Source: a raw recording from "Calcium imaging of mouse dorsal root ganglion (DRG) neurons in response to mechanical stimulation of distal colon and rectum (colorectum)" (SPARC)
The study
The authors record dorsal root ganglia (DRG, T12 to S1) kept ex vivo, still connected to the mouse colorectum. They stimulate the colorectum mechanically, then chemically, to characterise its sensory neurons and locate them among the ganglia.

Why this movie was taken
It is one of many recordings in the collection and was not chosen for what it shows. It films the L5 ganglion of a female, 20.1 weeks, zymosan group (not explained in the record). VGLUT2 sensory neurons express GCaMP6f, brighter when calcium rises. The file name suggests graded distension, probably steps from 15 to 60 mmHg; onset times are not recorded. Only a small share of the neurons serve the colon. Top: widefield fluorescence, reduced in size. Bottom: the same field, aligned, showing each spot's rise over baseline relative to its surroundings (black none, white 4%), lightly smoothed; changes shared by the whole field are hidden, while movement, focus shifts or debris can light up. 175 frames, 0 to 34.8 s, one kept in 12, so brief events can be missed. Scale unknown.

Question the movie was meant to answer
Do any neurons in this ganglion change their calcium signal during the colorectal stimulus, and if so where and when?

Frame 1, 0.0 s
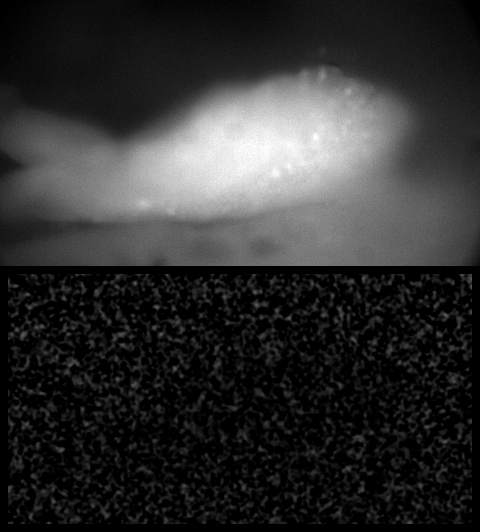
The ganglion houses the cell bodies of sensory neurons, each with one axon that splits at a T-junction into a branch to the periphery and a branch to the spinal cord. When distension stretches a colorectal ending, mechanically gated channels depolarise it. Spikes travel up the axon and can invade the soma, where voltage-gated channels admit calcium and GCaMP6f brightens. A soma's signal therefore reports firing that began in the gut. Graded pressure can separate low-threshold from high-threshold afferents, the latter including many nociceptors. In mice, colorectal afferents are concentrated in thoracolumbar and lumbosacral ganglia on either side of L5, so responders here should be few, perhaps none. Zymosan is used elsewhere to inflame and sensitise the colon, but its role here is not stated.

The ganglion now appears at rest. Its body tapers at one end into two strands, probably nerve or root. Small bright somata resolve mainly toward the opposite end and along one flank, while most of the tissue gives a diffuse glow from out-of-focus, labelled neurons. The bright somata may express more GCaMP, hold higher resting calcium or simply lie in focus; brightness alone does not mean firing. The map of rises shows only fine noise, with no soma-shaped signal.

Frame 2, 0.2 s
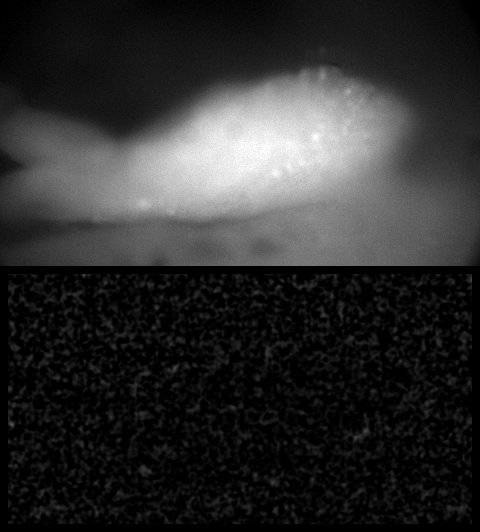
The ganglion's neurons still appear to be at rest, with no soma showing a convincing calcium rise over these 0.2 s. The map holds mostly the same fine noise. One faint patch coincides with the bright soma on the flank nearest the two strands, and another lies near the ganglion's edge toward the opposite end, but both barely exceed the surrounding flicker. A real calcium rise should persist, because GCaMP6f rises within tens of milliseconds of a spike but takes some hundreds of milliseconds to decay, and longer after a burst. A slight shift in focus or position could produce the same faint mark at the edge of a bright cell, so the flank soma is only a candidate to follow. The quiet fits a period before distension, or a pressure too low to recruit afferents here, but the pressure is not recorded in the frames.

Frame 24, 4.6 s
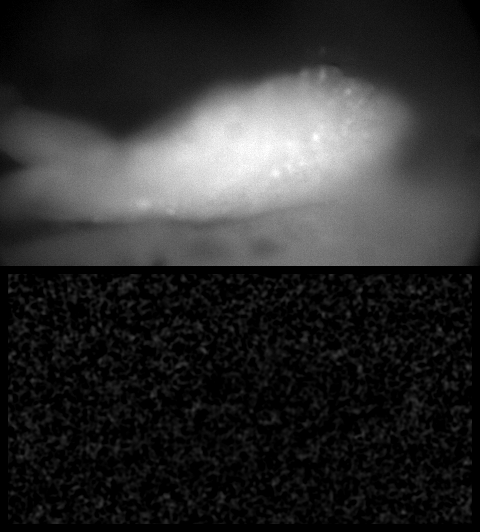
The ganglion's neurons stay quiet and the tissue stays still through 4.6 s, with no soma holding a calcium rise. The flank soma flagged earlier drops out as a candidate: its faint patch is gone by 1.0 s and does not return. The other patch, near the edge toward the opposite end, recurs faintly at the same place, but a smudge marks that spot in recordings of other animals too, so it is probably a fixed flaw in the optics rather than firing.

One small soma in the cluster at the ganglion's edge, toward the rounded end, is a weak candidate. A compact rise flickers over it from 1.0 to 2.0 s and again near 3.8 to 4.0 s without building. Occasional spontaneous spikes could do this, but so could noise on a cell at a steep edge of brightness.

Sustained firing in an in-focus colorectal neuron should have built up GCaMP signal over these seconds. Its absence, with a ganglion that has not been tugged, fits a colon not yet distended. Isolated spikes could still fall between the kept frames, or be blurred by the diffuse glow from deeper neurons.

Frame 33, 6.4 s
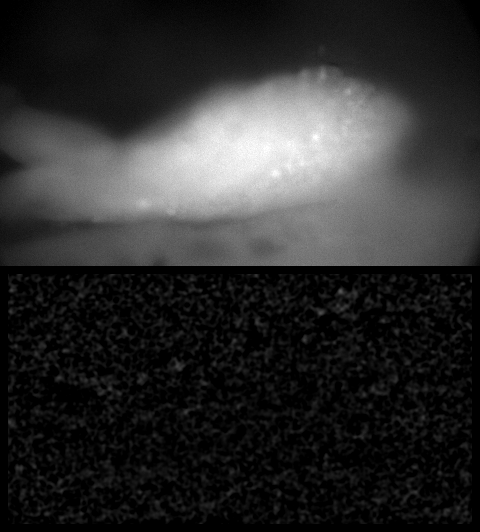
The ganglion's neurons give no convincing calcium response through 6.4 s, and the resolved somata have not shifted measurably. At 6.4 s faint marks appear together around the notch where the strands join, along the adjoining shoulder and in loose material beyond the edge at the opposite end. None has a soma's rounded shape, and those outside the ganglion cannot be neurons, so slight movement of loose tissue or noise is likelier than firing.

The weak patch near the opposite flank toward the rounded end, clear from 5.2 to 6.0 s, sits where one has recurred since the start. It overlies no in-focus soma and does not build, as a fixed flaw in the optics would.

The small soma in the edge cluster flickers again near 5.4 s, with a faint trace at 6.4 s, no stronger than before. With the tissue still and no new cell recruited, the colon is probably still undistended. Any spikes in that soma so far would be spontaneous.

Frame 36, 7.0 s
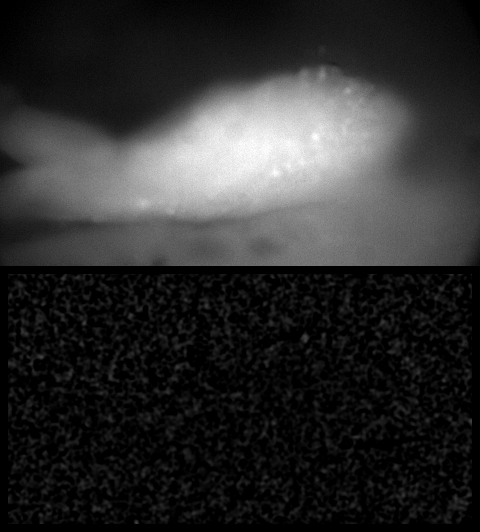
The ganglion is being pulled: from 6.6 to 7.0 s its somata shift together by roughly 0.2% of its length, toward the strands and the edge-cluster flank, and the surrounding tissue follows by less. The colorectum is still joined to the ganglion by its nerve, so this is probably the start of distension. Another distension recording of this ganglion begins a similar held shift near 7.5 s, whereas a mucosal-shear recording has only small, brief jerks.

The neurons do not clearly respond. A compact rise lies over the small soma in the edge cluster from 6.6 to 7.0 s, but the same cell gave similar flickers between 1 and 2 s and near 5.4 s, before the tissue moved. It is therefore not newly recruited, and a bright cell at an edge is sensitive to tiny shifts. Spontaneous spikes remain possible.

The marks around the notch and beyond the rounded end fade over the same interval. The other resolved somata stay quiet as the pull begins.

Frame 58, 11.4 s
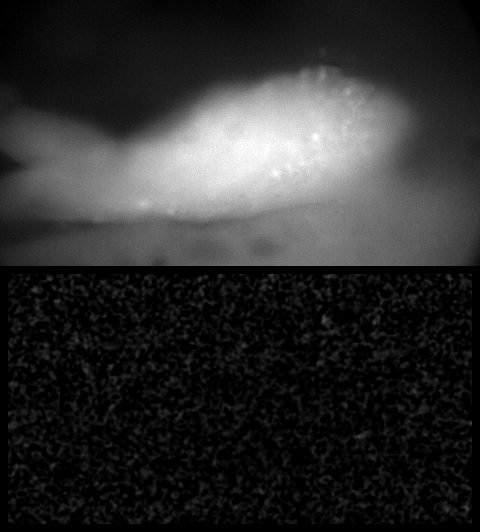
The colorectum has probably been distended once and released. The ganglion stays displaced from 7.0 to 11.2 s, then is back almost at rest by 11.4 s. A held shift of nearly 5 s with a sudden return suits a pressure step better than drift, and this preparation's published protocol uses 5 s steps of 15, 30, 45 and 60 mmHg (PMC6513768). This would be the first, mildest step, though no pressure is recorded here.

No soma brightens for the length of the hold. A low-threshold afferent should fire even at 15 mmHg, so none is visible among the in-focus cells. In that study the few responders found at L5, 7 of 791, were all high-threshold muscular afferents, so silence at this step is expected.

The rise over the edge soma is indistinct by 7.8 s and only flickers faintly near 9.4 to 9.6 s, unlike maintained firing. A new patch at 11.4 s lies outside the ganglion beside that cluster and appears as the tissue recoils, so it is probably loose material moving. A thin streak on the opposite flank marks the same fixed place as before.

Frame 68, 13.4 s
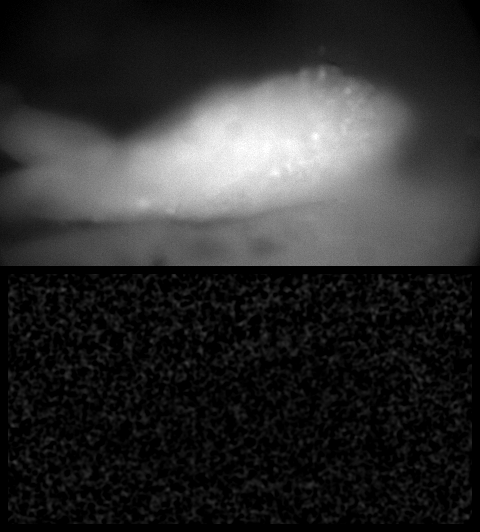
The ganglion rests close to its starting position from 11.4 to about 13.0 s, then is pulled again, having shifted further by 13.4 s than it did during the first hold. The second distension step has probably begun, after a pause of nearly 2 s.

The neurons stay quiet through the pause: no soma-shaped calcium rise appears over the edge cluster, the bright cells along the flank or the rest of the body. A neuron driven hard by the first step could have shown calcium clearing after release, and none does. The patch just outside the cluster is gone by 11.8 s, as loose material coming to rest would be. The streak on the opposite flank reappears near 12.4 to 12.6 s, with the tissue at rest, and is lost by 13.4 s as it moves; it matches the fixed mark seen there earlier rather than firing.

The first 0.2 s of the new pull recruit no visible soma, but this is too short to judge an afferent's response to the rising pressure.

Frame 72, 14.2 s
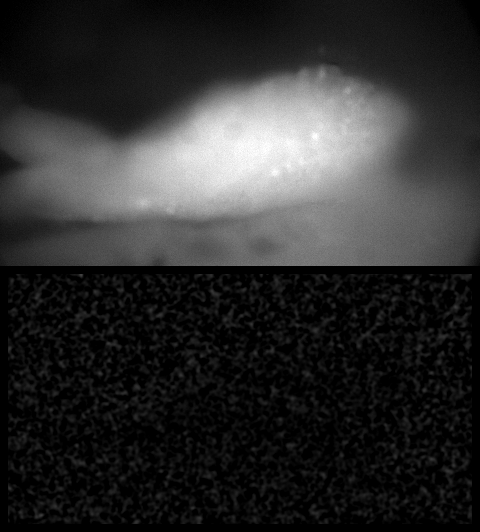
The ganglion is pulled further from 13.4 to 14.2 s, reaching nearly twice the displacement of the first hold. A stronger distension step would do this, since a fuller colorectum should draw harder on its nerve.

The somata show no convincing calcium rise as the pull grows. A faint arc following the rounded end at 13.4 s gives way to a weak smudge nearby at 13.6 s, and both are lost in the flicker by 13.8 s. They follow the tissue margin while it moves, so displacement is likelier than firing.

If this is the 30 mmHg step of the published protocol, it lies in the range where high-threshold muscular afferents begin to fire (PMC6513768). None is yet visible, although a burst strong enough to load an in-focus soma should leave a GCaMP6f signal across several of these frames. Single spikes, or activity in deeper neurons diluted by the diffuse glow, could still go undetected.

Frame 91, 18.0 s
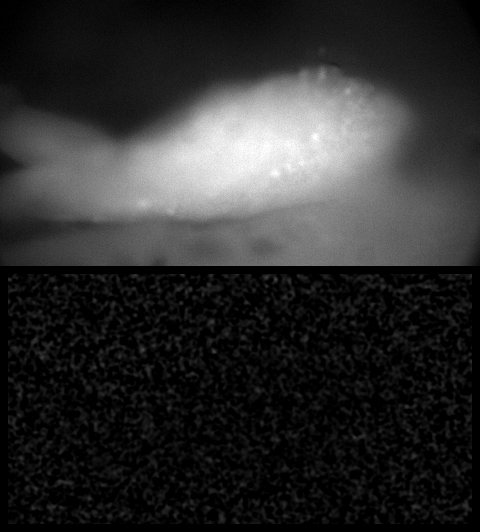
One neuron inside the ganglion body probably fires briefly during the second distension step. A compact, roughly soma-sized rise appears at 14.4 s between the edge cluster and the brightest soma of the nearby row, about 1.2 s after the pull began. Local brightness climbs by about 1.7% at 14.6 to 14.8 s and is back to baseline by 15.2 s. Unlike the marks made by movement, it lies away from any margin, appears while the tissue is nearly still, and exceeds the usual noise within the ganglion. A quick rise and loss within a second fits GCaMP6f after one or a few spikes.

No bright cell is resolved there, so the source would be a dim or slightly deeper neuron. A single event cannot separate a briefly recruited afferent from a spontaneous spike, and passing debris is not excluded.

The pull is held at about twice the first displacement until 17.6 s and released by 18.0 s. No soma stays bright with it. The arc on the shoulder at 16.8 s follows the margin, so movement is likelier than firing.

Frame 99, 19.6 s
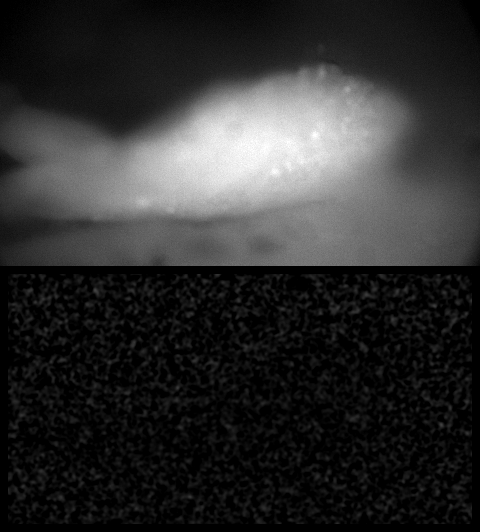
The ganglion rests from 18.0 to 19.4 s, then jumps within 0.2 s to a displacement half again as large as in the second hold. The third distension step has probably begun, and the faster pull suggests a larger pressure rise at the colorectum.

No neuron gives a calcium response in the pause or at the jump. The mark on the flank opposite the edge cluster, visible from 18.2 to 19.2 s, lies where patches appeared earlier whenever the tissue was near rest. It is thin, overlies no resolved soma and disappears before the jump, as expected of a fixed flaw in the optics rather than GCaMP6f decaying after spikes.

Tiny points beside the flank somata nearest the strands at 19.0 s, and in loose material just outside the edge cluster at 19.4 s, do not last. One flank soma looks less distinct at 19.6 s, consistent with the tissue moving slightly out of focus. The body neuron that brightened near 14.6 s stays silent so far.

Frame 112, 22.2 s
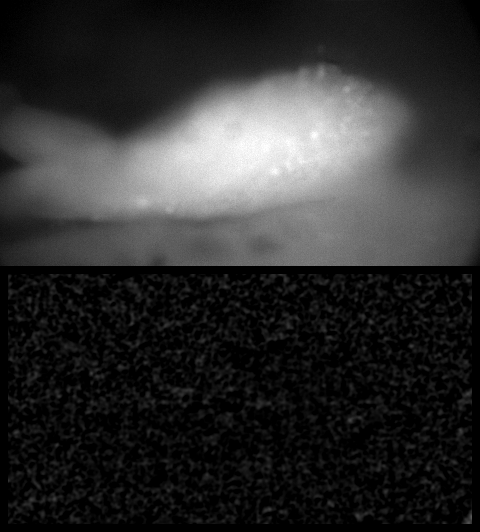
The ganglion stays under tension from 19.6 to 22.2 s, and its displacement creeps up to almost twice that of the second hold. Slow creep after a sudden jump is what a soft nerve and ganglion would show under a maintained pull, so the third distension step is probably being held.

No resolved neuron shows the building or maintained signal expected of a high-threshold afferent firing at this pressure. The body neuron that brightened 1.2 s into the second step does not do so at the same delay here, which weakens the case that distension drove it.

A faint streak along the margin at the edge cluster at 20.0 s is displacement of that bright border. The patch just inside the shoulder and the one on the opposite flank, both present from 21.4 to 22.2 s, lie at spots where flaws in the optics also appear in recordings of other animals; they show up because the tissue now sits shifted beneath them. A dim, deeper neuron could still be hidden by the glow.

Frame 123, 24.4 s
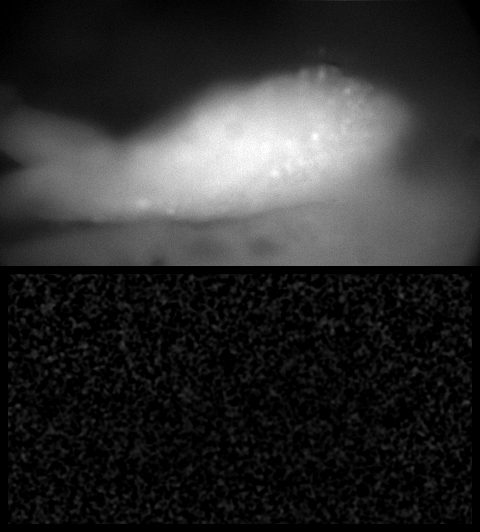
The ganglion remains pulled until 24.2 s, then springs most of the way back by 24.4 s. The hold lasts nearly 5 s, like the two before it, so the colorectum has probably been released from a third, stronger distension step.

The neurons are not visibly recruited. The patch beneath the shoulder recurs in place, clearest at 24.0 s, with similar marks around the darker round spot in the ganglion body, and they fade as the tissue returns. Fading with the tissue's return argues against intermittent firing, because separate cells would not lose calcium together. The same spots mark recordings of other animals, so these, including the darker round spot, are probably fixed flaws in the optics that stand out when tissue shifts beneath them.

If this was a noxious step, a high-threshold muscular afferent in focus should have held its GCaMP6f signal for seconds. None did. Weak firing in deeper neurons, or spikes too sparse to survive the frame sampling, could be missed.

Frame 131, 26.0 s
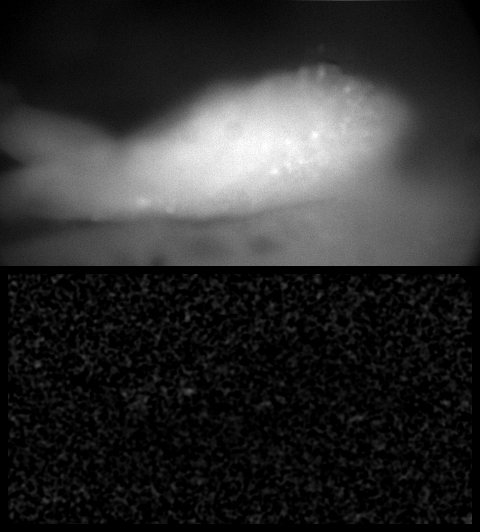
The ganglion rests near its starting position from 24.4 to 25.8 s, then is pulled away again: by 26.0 s it has moved about as far as during the third hold. The fourth distension step has probably begun, after a pause like the earlier ones.

The neurons stay at baseline through the pause, without a lingering signal or an off-response. The patch beneath the shoulder is indistinct from 24.6 to 25.8 s, while the tissue rests, and reappears at 26.0 s exactly as the tissue shifts. That timing makes intermittent bursts in a deep soma unlikely and fits a fixed flaw in the optics seen against moving tissue. A diffuse patch near the notch appears with it.

A small point just outside the upper strand at 25.8 and 26.0 s lies where no soma should be, so it is debris or noise. No in-focus soma has brightened at the onset, although 0.2 s is too short to exclude recruitment.

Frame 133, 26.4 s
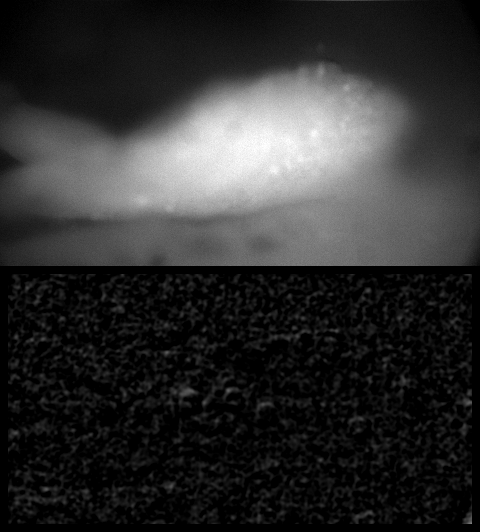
The ganglion is drawn further from 26.0 to 26.4 s, reaching a displacement of about 1.2% of its length, half again as large as in the third hold. Each pull so far has been stronger than the last, as graded distension of the attached colorectum would produce, so this is probably the highest-pressure step.

The neurons give no soma-shaped calcium rise at its onset. The mark beneath the shoulder strengthens and spreads, and curved marks appear with it at the darker round spot, deeper in the body and toward the flank. Calcium filling a soma should give a rounded rise, whereas these are thin arcs bowed the same way, as fixed flaws in the optics would leave when tissue is displaced beneath them.

The resolved somata shift together and soften slightly, so the pull also moves them a little out of focus. That could lower a cell's apparent brightness and partly mask a small response.

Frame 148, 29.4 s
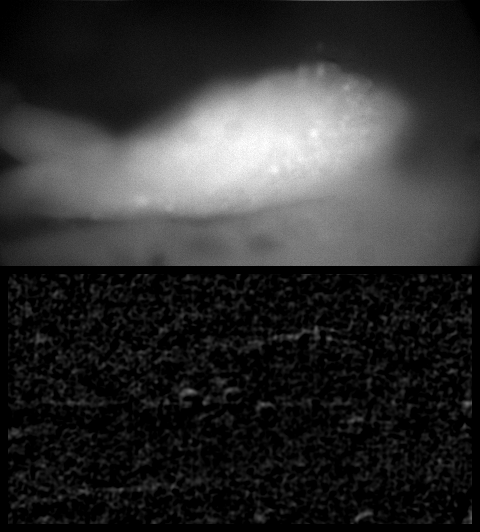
The ganglion is held at its largest displacement through 29.4 s, creeping slightly further to about 1.3% of its length, while its resolved neurons show no calcium response. A sudden pull followed by slow creep again suits a maintained distension step, probably the fourth and strongest of the graded series.

At the highest pressure a high-threshold muscular afferent should be firing hardest, and repeated spikes should keep its soma bright for seconds. No in-focus soma does so, and the body neuron that brightened near 14.6 s stays at baseline. Colorectal neurons with visible somata are therefore probably absent from this focal plane, or their firing is too weak to emerge from the glow.

The mark beneath the shoulder sharpens into a crescent from 28.4 s, matched at the darker round spot, deeper in the body and in tissue outside the ganglion; with a straight line crossing beyond its borders, these are fixed optical features. The streak along the edge cluster follows the displaced margin rather than individual somata.

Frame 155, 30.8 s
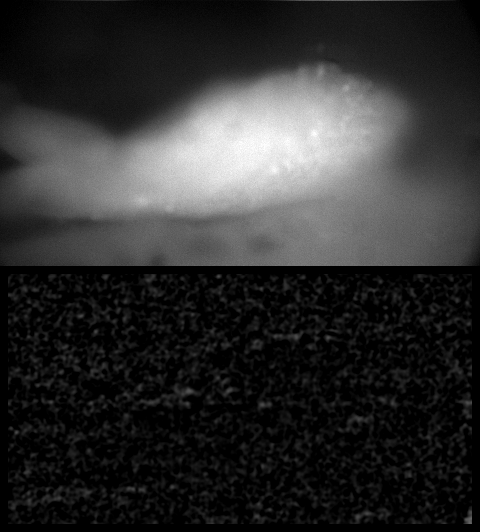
The ganglion stays fully displaced until 30.6 s and begins to return at 30.8 s, having recovered about a tenth of its shift. The distending pressure has probably just been released, nearly 5 s after this step began.

The resolved neurons still show no calcium response. The crescents beneath the shoulder, at the darker round spot, deeper in the body and outside the ganglion persist to 30.6 s, then weaken together by 30.8 s, and the streak along the edge cluster fades with them. Separate neurons would be unlikely to lose calcium in step with non-neuronal tissue, so this shared fading reports displacement.

The patch on the flank opposite the cluster, a small arc at 30.4 to 30.6 s, dims with the others and overlies no resolved soma, so it is another fixed optical mark.

An afferent that had fired throughout the hold would still be bright at this moment, since GCaMP6f outlasts the last spikes. None is.

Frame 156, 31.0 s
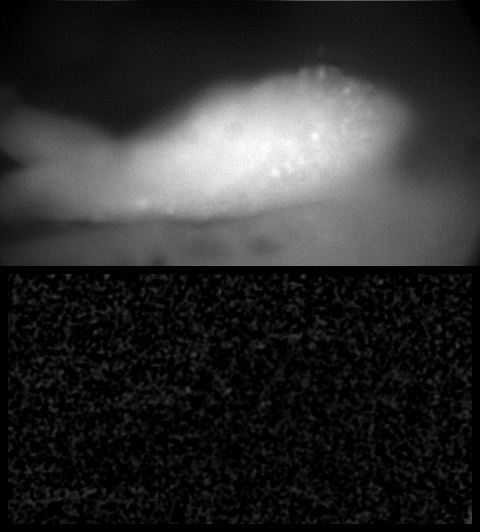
The ganglion springs back: between 30.8 and 31.0 s it loses about two thirds of its displacement, and its neurons still show no calcium response. Somata in the body and along the flank shift together, and so do the dark patches in the tissue outside. Several somata look crisper, as cells returning to focus would, without a soma-shaped rise.

The crescents in the body and the streak along the edge cluster sink almost into the flicker as the tissue returns, as marks of displacement should. Calcium signals in separate neurons would more likely fade at their own rates.

This is the fourth such recoil, and each has ended a pull lasting nearly 5 s. That regularity fits release of colorectal distension far better than a bath disturbance or drift, so the end of the last step probably falls here. No visible neuron marks it with an off-response.

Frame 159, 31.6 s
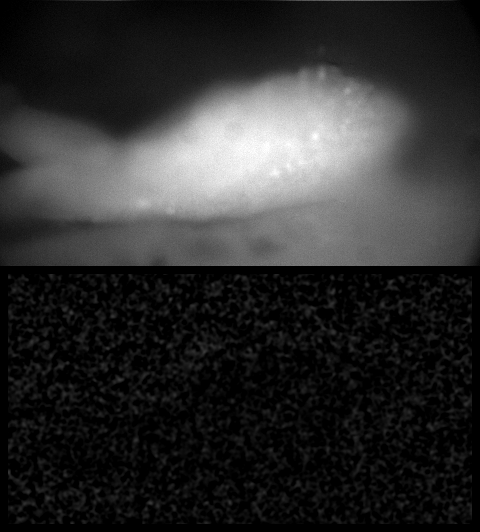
The ganglion keeps relaxing from 31.0 to 31.6 s, losing about a third of the displacement left after its recoil, while its neurons stay at baseline. A fast spring back followed by a slow tail is typical of soft, stretched tissue once a pull is removed.

The crescents and the streak along the edge cluster are nearly gone, leaving fine flicker and a very faint band along the shoulder, with no soma-shaped rise. The somata in the body and the second flank soma near the strands look slightly crisper, as tissue returning to focus would, without calcium entry.

The first second after release is informative: a soma loaded by seconds of firing should still be losing its GCaMP6f signal gradually, and an off-responding afferent would brighten now. No in-focus neuron does either. A dim or deeper neuron could still have fired unseen.

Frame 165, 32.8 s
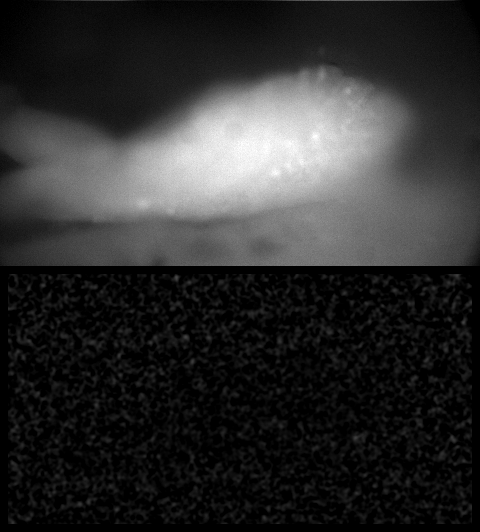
The ganglion's neurons stay at baseline through 32.8 s, with no soma-shaped calcium rise, as the tissue slowly completes its return. The very faint band along the shoulder beside the strands is gone by 32.2 s. It follows the tissue margin and is probably the last of the recoil rather than calcium clearing from a neuron.

At 32.8 s a weak point appears on the flank opposite the edge cluster, near the fixed mark that shows there when the tissue is close to rest. It barely exceeds the flicker and matches no resolved soma, so it is not a candidate neuron.

The second flank soma near the strands softens while small cells near the rounded end look better defined, as a slight tilt or refocusing would produce. With the tissue nearly still, sustained after-discharge in an in-focus neuron should be easy to detect, yet none appears. The colon has probably been emptied, although the pressure itself is not recorded.

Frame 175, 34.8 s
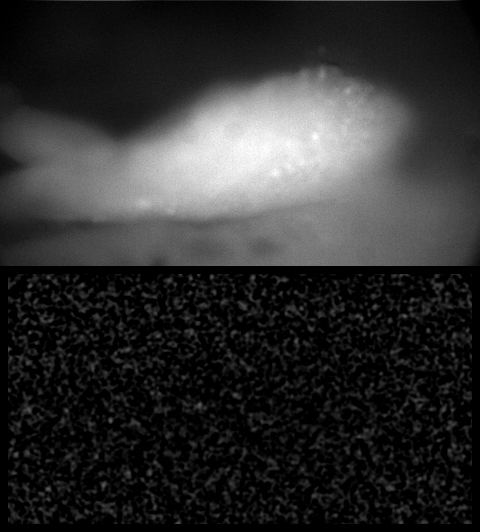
The ganglion's neurons finish the recording at baseline, with no soma-shaped calcium rise from 32.8 to 34.8 s. The tissue lies close to its starting position, with about an eighth of its largest displacement remaining. At 34.8 s the flicker strengthens everywhere, including outside the ganglion where there are no somata, so it is measurement noise rather than neurons firing together.

Over the whole movie the ganglion was pulled and released four times, by roughly 0.6, 1.3, 2.2 and 3.8 in relative terms, each for nearly 5 s. That pattern probably marks four rising distension steps. No resolved neuron showed a maintained signal during any of them.

The one credible neuronal event is the brief rise inside the body at 14.4 to 15.0 s, early in the second step, which did not recur in the stronger steps. The flicker over the edge soma began before the first pull and is weaker evidence.

This silence fits the sparse colorectal supply of L5. Isolated spikes and firing in deeper neurons could have escaped detection.

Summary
DRG somata sit along the axons linking colorectum to spinal cord. When stretch fires an ending, spikes can invade the soma, calcium enters, and GCaMP6f brightens. Maintained firing should therefore hold a rounded, soma-shaped signal for seconds.

The ganglion was pulled and released four times: about 6.6–11.2, 13.2–17.8, 19.6–24.2 and 26.0–30.8 s. Each pull was larger than the last (relative size 0.6, 1.3, 2.2 and 3.8; the largest about 1.3% of the ganglion's length), crept slightly while held, and ended in a quick recoil. This is probably graded colorectal distension tugging on the nerve.

No resolved soma stayed bright during any pull. One compact rise inside the body, between the edge cluster and the brightest soma of the row, began at 14.4 s, reached about 1.7% and ended by 15.2 s. A soma in the edge cluster flickered weakly, but did so from 1.0 s, before any pull.

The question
Partly answered. One neuron probably changed its calcium, briefly, about 1.2 s into the second step. It did not respond to the stronger third and fourth steps, so it is a possible rapidly adapting response or a chance spike, not a confirmed colorectal afferent. No resolved soma was driven for the length of a step; a held rise of about 2% in a sharply focused soma should have shown, least surely in the last step, when movement and softer focus could mask it.

Timing can be inferred although no pressure is recorded. The published protocol for this preparation uses 5 s steps of 15, 30, 45 and 60 mmHg (PMC6513768), and the four pulls match its number and length. Another distension recording of the same ganglion shows four similar pulls; a mucosal-shear recording shows none. In the published work only 7 of 791 colorectal afferents lay in L5, all high-threshold, so near silence is expected. The crescents at 26–31 s are fixed flaws in the optics, since they recur at the same places in another animal. Deep neurons and spikes between kept frames could escape detection.

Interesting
1. The ganglion's movement appears to report the stimulus. I am sure of the four graded pulls and fairly confident that distension causes them. Synchronised pressure records, and a repeat with the nerve slackened, would test this.

2. The event at 14.4–15.0 s might be a rapidly adapting or spontaneously firing neuron. Confidence is moderate that it is calcium and low that distension drove it. The full-rate recording and repeated steps at the same focus would show whether it recurs at a fixed delay; axonal block would show whether it needs spikes from the colon.

3. A strong pull might itself excite or distort axons near the ganglion. No soma brightened in step with the largest pulls, which suggests that traction of this size does not drive the visible cells. Pulling the nerve with the colon empty would test this directly.

